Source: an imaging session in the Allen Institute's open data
# Teams of persistently active neurons in motor cortex, around a cell that did not learn

The usual picture of the upper layers of motor cortex is a field of quiet neurons, each breaking its silence now and then with a burst. This experiment was built around one such neuron, whose bursts earned a mouse water. But 11 of the 20 hand-picked cells followed during the task were of another kind. They were seldom quiet for long, and they rose and fell in small teams. One team brightened around each reward. A second peaked a tenth of a second after the tone that opened a trial and sank during drinking. A third paused as licking began and then rebounded. The same teams were there, almost unchanged, before the task started.

The neuron that controlled the water took little part in this, and it showed no sign of learning. Afterwards, when cells were fired with light, most had almost no effect on their recorded neighbours. Firing any of three, however, raised the same two followers about 80 ms later, through synapses or perhaps through stray light.

## The circuit and the experiment

The cells lay 170 µm deep in layer 2/3 of primary motor cortex, in a nine-month-old female mouse. In this layer, excitatory pyramidal neurons are interwoven with several types of inhibitory interneuron. The mouse carried a calcium indicator and the light-gated channel ChRmine under the control of Slc17a6, a gene of glutamate-releasing neurons. It had also received a virus that puts a second indicator, jGCaMP8s, into neurons generally. A visible cell could therefore be either excitatory or inhibitory.

Calcium fluorescence is a smoothed reflection of firing, and changes are given here as a percentage of a cell's baseline brightness. The experimenter picked the cells by hand, so their proportions are not a census of the cortex.

Twenty cells were imaged 58 times a second, for five minutes without a task and then for 21 minutes of a brain-computer interface task. A tone opened each trial. The brighter one chosen cell became (the conditioned neuron), the faster a spout travelled the 6 mm to within reach of the tongue. The mouse completed 87 trials. A typical one ended in about 13 licks over roughly two seconds, and probably a few more, since licks were not logged between trials. Finally, a second and largely different selection of 20 cells was imaged for 34 minutes during targeted light stimulation.

## Two ways of being active

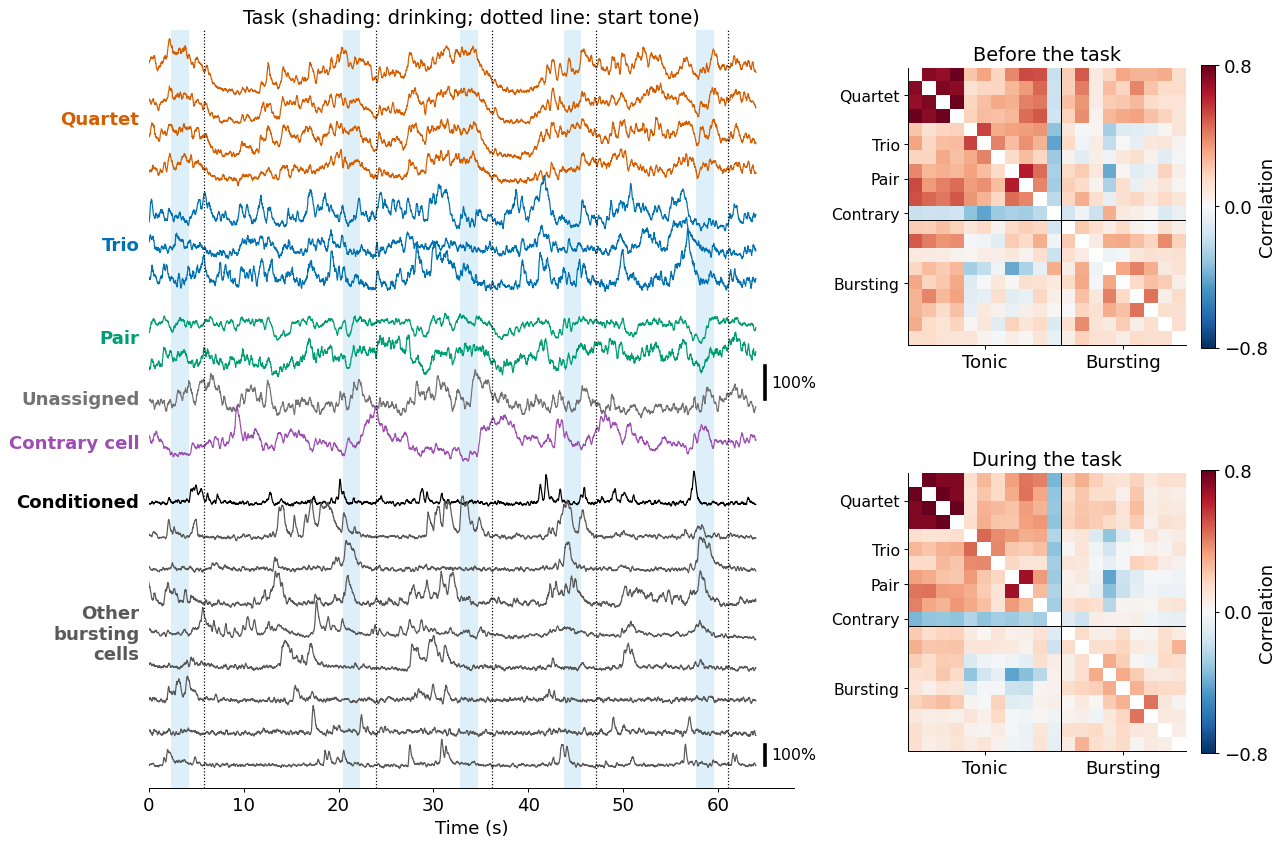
Nine cells, the conditioned neuron among them, were bursting cells. Each produced 7 to 20 calcium transients a minute during the task. A typical transient raised brightness by 70 to 110% and was 0.3 to 0.4 s wide at half height. Bursts tended to bunch together: the spread of the intervals was 1.1 to 1.4 times their mean, where random timing would give 1. These cells spent only 7 to 26% of the time above the bottom quarter of their range.

The other eleven were tonic cells, which spent 47 to 82% of the time above that level. Their brightness wandered continuously over a roughly twofold range. Skewness, a measure of how much a signal is dominated by rare peaks, separated the two kinds cleanly during the task: 1.8 to 4.5 for bursting cells, and below 1 for all tonic cells, although one of these had reached 2 beforehand. Another tonic cell even had negative skewness. Its normal condition was to be on, and its conspicuous events were pauses.

A continuous signal might be only the glow of surrounding axons and dendrites, but that glow should appear in the bursting cells too. When the four most tightly linked tonic cells swung from low to high, brightening by 52 to 99%, the level between bursts in the bursting cells rose by about 10% at most.

The tonic cells probably fire fast enough for the calcium from successive spikes to merge. That suggests interneurons. In layer 2/3 of mouse touch cortex, the parvalbumin and VIP types fire at high rates even spontaneously (Cell Reports, 2016; PMC4850419). No marker confirms the identity of any cell here, so this remains an inference from their activity.

## The tonic cells form teams that precede the task

Nine of the tonic cells fell into three teams. During the task, members of a quartet correlated with one another at 0.77 on average, a pair at 0.68 and a looser trio at 0.41. Correlations between teams were 0.20 to 0.32, and those among bursting cells averaged 0.13. The quartet was not one cell seen four times. Its members shared almost none of their frame-to-frame noise (0.03 or less), whereas one cell that had been outlined twice shared 0.69 with its copy.

A tenth tonic cell belonged clearly to no team. The eleventh ran against all the others, with correlations of −0.22 to −0.35. This contrary cell brightened when the rest dimmed, both before and during the task. It may be held down by them and released when they let go.

That day's task did not create this arrangement, although earlier training could have shaped it. Beforehand, the quartet, pair and trio had internal correlations of 0.75, 0.63 and 0.41. Across all 55 pairings of tonic cells, the pattern before the task matched the pattern during it with a correlation of 0.97. For bursting cells the match was 0.41, although five minutes holds few bursts from which to judge.

The teams mostly followed something other than the trial. Tones, rewards and licks predicted only 9 to 12% of a quartet cell's variance in held-out stretches of time. The other recorded cells, team-mates included, predicted 69 to 76%, and still 66 to 73% when the relationship was taken entirely from the period before the task. Discounting both task events and measured brain motion left the three teams' correlations at 0.73, 0.66 and 0.36. The conditioned neuron stood at the other extreme: its neighbours predicted just 5% of its variance.

The likely basis is that team-mates draw on the same inputs. In visual cortex, interneurons of the same molecular type are more correlated during spontaneous activity than those of different types, and the types differ in how they follow arousal (Nature, 2022; PMC9279161). A reasonable guess is that each team here is a few members of one interneuron type. What they track could well be posture, fidgeting or arousal, none of which could be followed here.

## Drinking pulls the teams apart

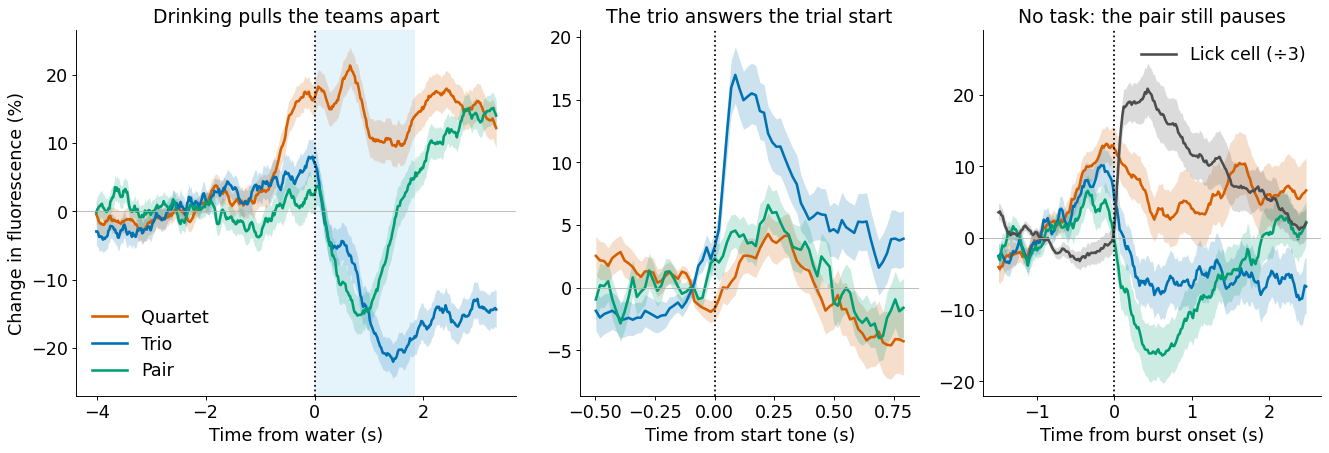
The three teams were all positively correlated, yet around each reward they went separate ways. The quartet began rising in the last second before the water, as the spout closed in. It averaged 13% above its earlier level during drinking and was still 15% up about three seconds after the water.

The trio fell as the mouse drank, reaching −21% at 1.4 s, and remained about 15% down near three seconds. The pair fell sooner, to −15% at 0.9 s, and then overshot to +15% by about three seconds. The two remaining tonic cells also dimmed. In all, seven of the eleven tonic cells were suppressed during drinking. Each team member repeated its own time course in the first and second halves of the session, with correlations of 0.68 to 0.91.

Six of the bursting cells meanwhile peaked in sequence. The conditioned neuron came first, 0.24 s before the water, as the rules of the task favour. Three others peaked about 0.1 s after the water, one at 0.6 s and one at 0.8 s. The last of these, called the lick cell below, gave the largest drinking response, about 60%.

Licking also shifted the brain, by a micrometre or so, and this complicates the reading. The relation between motion and brightness seen before the task would account for nearly all of the quartet's rise, but for half or less of either dip. Motion and drinking are so closely tied that, allowing for delays, motion during the task predicts most of both dips and the pair's rebound too. Yet the dips persisted when the brain hardly moved. From the stillest third of trials to the most restless, the shift nearly tripled, while the trio's fall stayed at 18% and the pair's went from 10% to 16%. The dips are therefore unlikely to be mere displacement. The quartet's rise, which doubled from 9% to 19%, is the least specific, and may accompany any movement.

If the tonic cells are inhibitory, a reward does not simply turn inhibition up or down. It passes inhibition from one set of cells to another over about three seconds. Interneuron types contact different parts of a pyramidal cell, so such a handover could change which inputs get through. That consequence is a conjecture.

## Only the trio answers the start of a trial quickly

At the start of a trial, all three trio cells jumped by 12 to 20%. The response peaked about 0.1 s after the tone and had largely faded by 0.4 s. The trio rose on 76% of trials, where chance would give half. The response did not wear off, averaging 12% in the first half of the session and 18% in the second. None of the other 17 cells rose by more than 5% in the same window. The conditioned neuron, the one cell for which the tone should have mattered, did not respond.

The spout began to withdraw 0.18 s before the tone, and the trio was already about 5% up when the tone sounded, so the departing spout may be part or all of the trigger. Either way, news of a new trial reached this patch of cortex quickly and selectively. The trio probably receives a sensory or alerting input that the other teams get weakly or not at all. This response also gives independent support for treating the three cells as a team, since their ongoing correlation was the weakest.

## The pair's pause needs no reward

The pair paused at other times too, and these pauses coincided with bursts in the lick cell. During the task, 104 of that cell's bursts began more than 2.5 s from any recorded lick. In the second that followed, the pair dimmed by 15% on average, and it fell on 79% of occasions. Before the task, 46 bursts gave the same result: a 15% drop, with a fall on 78% of occasions. No set of time-shifted bursts, out of a thousand, produced so deep a dip. Burst and pause were nearly simultaneous, with the pause trailing by about 50 ms or less.

The pause seen during drinking is therefore one that the circuit also produces with no water on offer. The tonic teams swell for a few hundred milliseconds, then the lick cell bursts and the pair drops away. The lick cell is unlikely to be the sole cause, because during the task bursts in at least two other cells came with pauses almost as deep (11 to 14%). Bursts in the conditioned neuron came with almost none (3%).

The simplest explanation is a shared command, perhaps for a mouth movement that never touches the spout, which excites some pyramidal cells and inhibits the pair. The brain did shift sideways at these moments, about a third as far as during drinking. The pair's withdrawal might in turn help those cells fire. One result goes against a general gating role for the tonic cells, however. Bursting cells fired no less after the quartet had been at its highest than after it had been at its lowest (10 against 7.5 new bursts a minute).

## The conditioned neuron earned water without learning

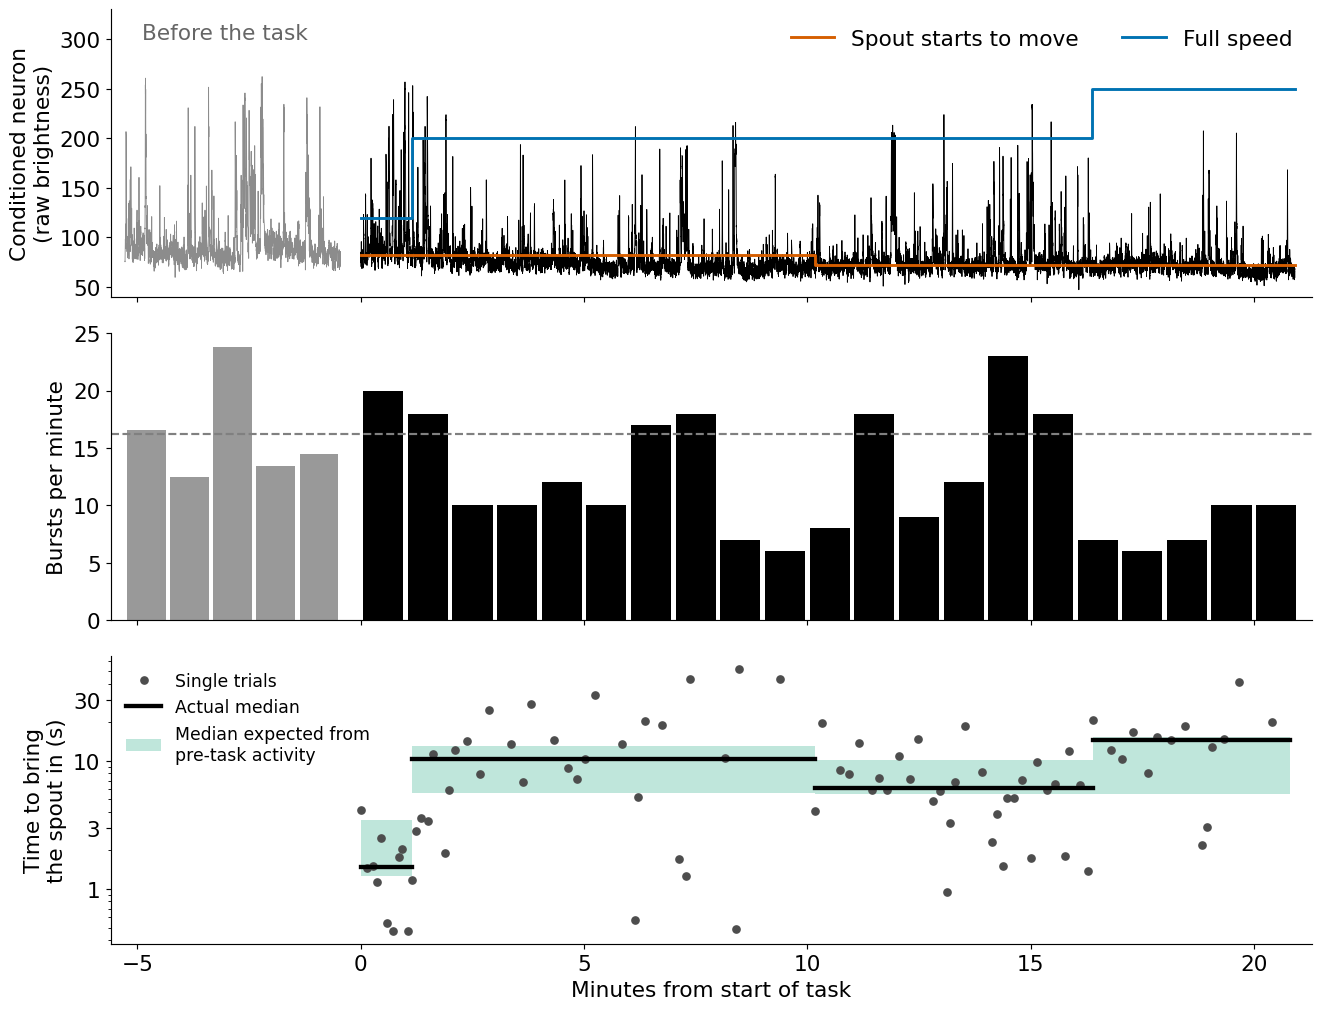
In a published version of this task, mice raise the activity of the conditioned neuron within minutes, and more than that of its neighbours (bioRxiv preprint, 2026; PMC12991118). That did not happen here. The cell burst 16 times a minute before the task and 12 times a minute during it, with no upward trend. Over the last 14 trials it managed only 7.5 a minute. Two other bursting cells, which earned nothing, doubled and tripled their rates during the task.

The mouse nevertheless succeeded on every completed trial, because it was allowed 100 s, against 10 s in the published version. Only 54 of the 87 trials would have met the shorter limit.

Performance did change, but it changed with the settings. The median time to bring in the spout was 1.5 s over the first ten easy trials and 10.3 s once the experimenter demanded more. The cell's baseline brightness also sank by 18% in the first nine minutes, about twice the typical cell's loss, which took it further below the level needed to move the spout. When the experimenter lowered that level, the median improved to 6.2 s. After a final increase in difficulty, as the cell also grew quieter, it slowed to 14.6 s.

The cell's ordinary activity is enough to explain these times. Its pre-task firing, run through the same rules at the same baseline brightness, would have brought in the spout in a median of 8.7 s after the easy trials (95% range 6.8 to 10.6 s). The real figure was 8.0 s. One comparison is more favourable to the mouse: random starting points in the cell's task activity gave a slower 10.2 s. Bunched bursts account for at least half of that advantage, since an active spell that ends one trial carries into the next.

Why the cell did not learn is open. With such a generous deadline, waiting was always rewarded. The cell was also nearly independent of the recorded population, so shifts in the activity it shared with those neighbours would have offered little hold on it. The amount of earlier training is not recorded.

## Three cells seem to recruit the same two followers

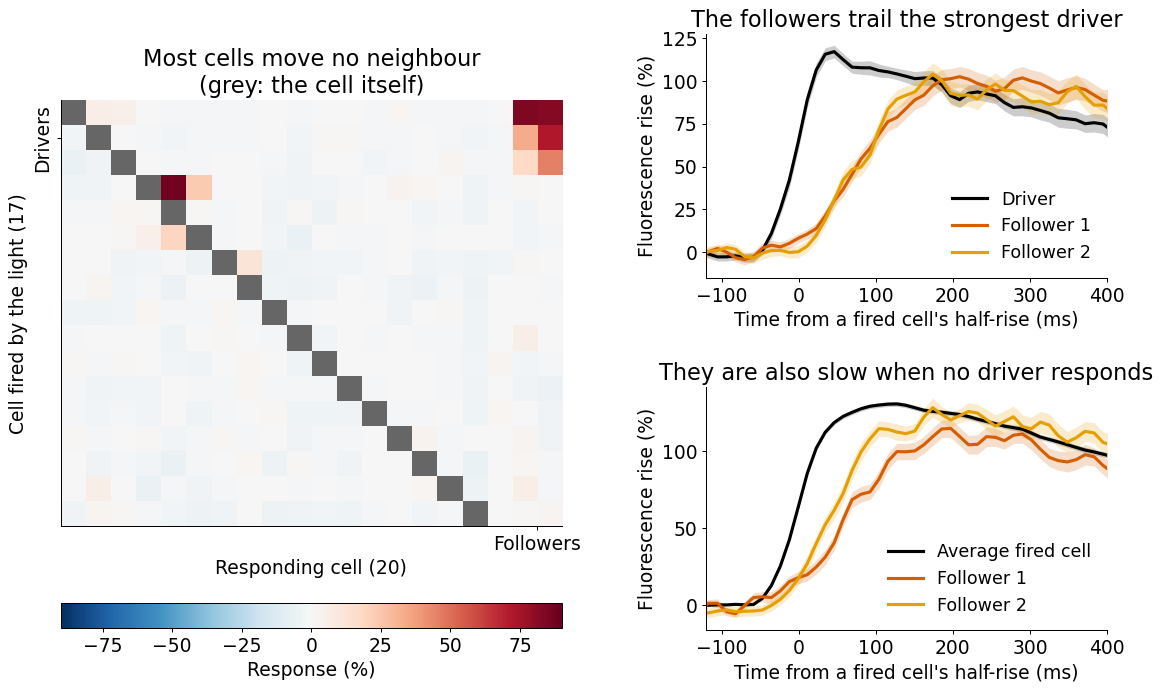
In the last part of the session, light pulses arrived about every 1.1 s. Their timing and targets have to be inferred from the cells themselves. The rhythm is clear: for the typical cell, 82% of its sharp rises fell on the beat set by the other cells, against 14% by chance. Seventeen cells answered pulses abruptly, usually one cell at a time, typically doubling in brightness.

Most of these bursts left the other cells unmoved. Of 323 combinations of a fired cell and a neighbour, 313 showed a change of less than 10%. Ten showed a larger increase, one of them only barely. In three more, the neighbour reached half its peak within 3 to 26 ms of the fired cell, which most likely means that light or fluorescence spilled between nearby cells.

In the other six, pulses that fired any of three driver cells also raised the same two followers. The followers rose by 16 to 81% and reached half their peak about 70 to 100 ms after the driver. Each answered about 90% of the strongest driver's 83 pulses, compared with 3% when cells other than the drivers were fired. Larger bursts went with larger responses. As another driver's response grew from 125% in its weakest third of pulses to 215% in its strongest, one follower's response tripled, from 30% to 97%, although a larger dose of light could have enlarged both.

This resembles a known circuit. In layer 5 of rat cortical slices, synapses from pyramidal cells onto Martinotti cells, a kind of somatostatin interneuron, strengthen during a burst. One pyramidal cell firing fast can thereby recruit them, and the resulting inhibition begins after about 110 ms. Those connections are also commoner than connections between pyramidal cells, 43% against 14% (PLoS Biology, 2010; PMC2935452). Single spikes in the living mouse, by contrast, have little effect on somatostatin cells (Nature Communications, 2018; PMC5906477). Convergence, delay and dependence on burst size would all fit followers of this type.

The evidence stops short of showing synapses. Each follower also rose without any recorded driver on about 80 pulses, much the same share as a fired cell, so these were probably the pulses aimed at it. Even then it lagged a typical fired cell by 40 to 55 ms. More than half of the delay may therefore be the followers' own sluggishness. If they answer light directly, they carry ChRmine and are more likely excitatory than Martinotti cells, and stray light meant for the drivers could be what raises them. Unseen cells could also be responsible, since the session record lists four targets for each pulse.

Finally, 83 spontaneous bursts in the drivers did not recruit the followers. Those bursts were only a third to two-thirds the size of the evoked ones, so they may have been too weak. If the connections are real, they come into play only for unusually strong bursts.

## What this session adds

In this one patch of one mouse's cortex, the most orderly activity belonged to the cells that were on most of the time. Their partnerships were the same with and without a task, and the trial's events moved them team by team. Suppression was a large part of their response, and it could be seen because they had ongoing activity to lose. The bursting cells were far more independent, and the rewarded one, if anything, grew quieter. Whether the teams are distinct types of interneuron, and whether the two followers belong to any of them, this recording cannot say.

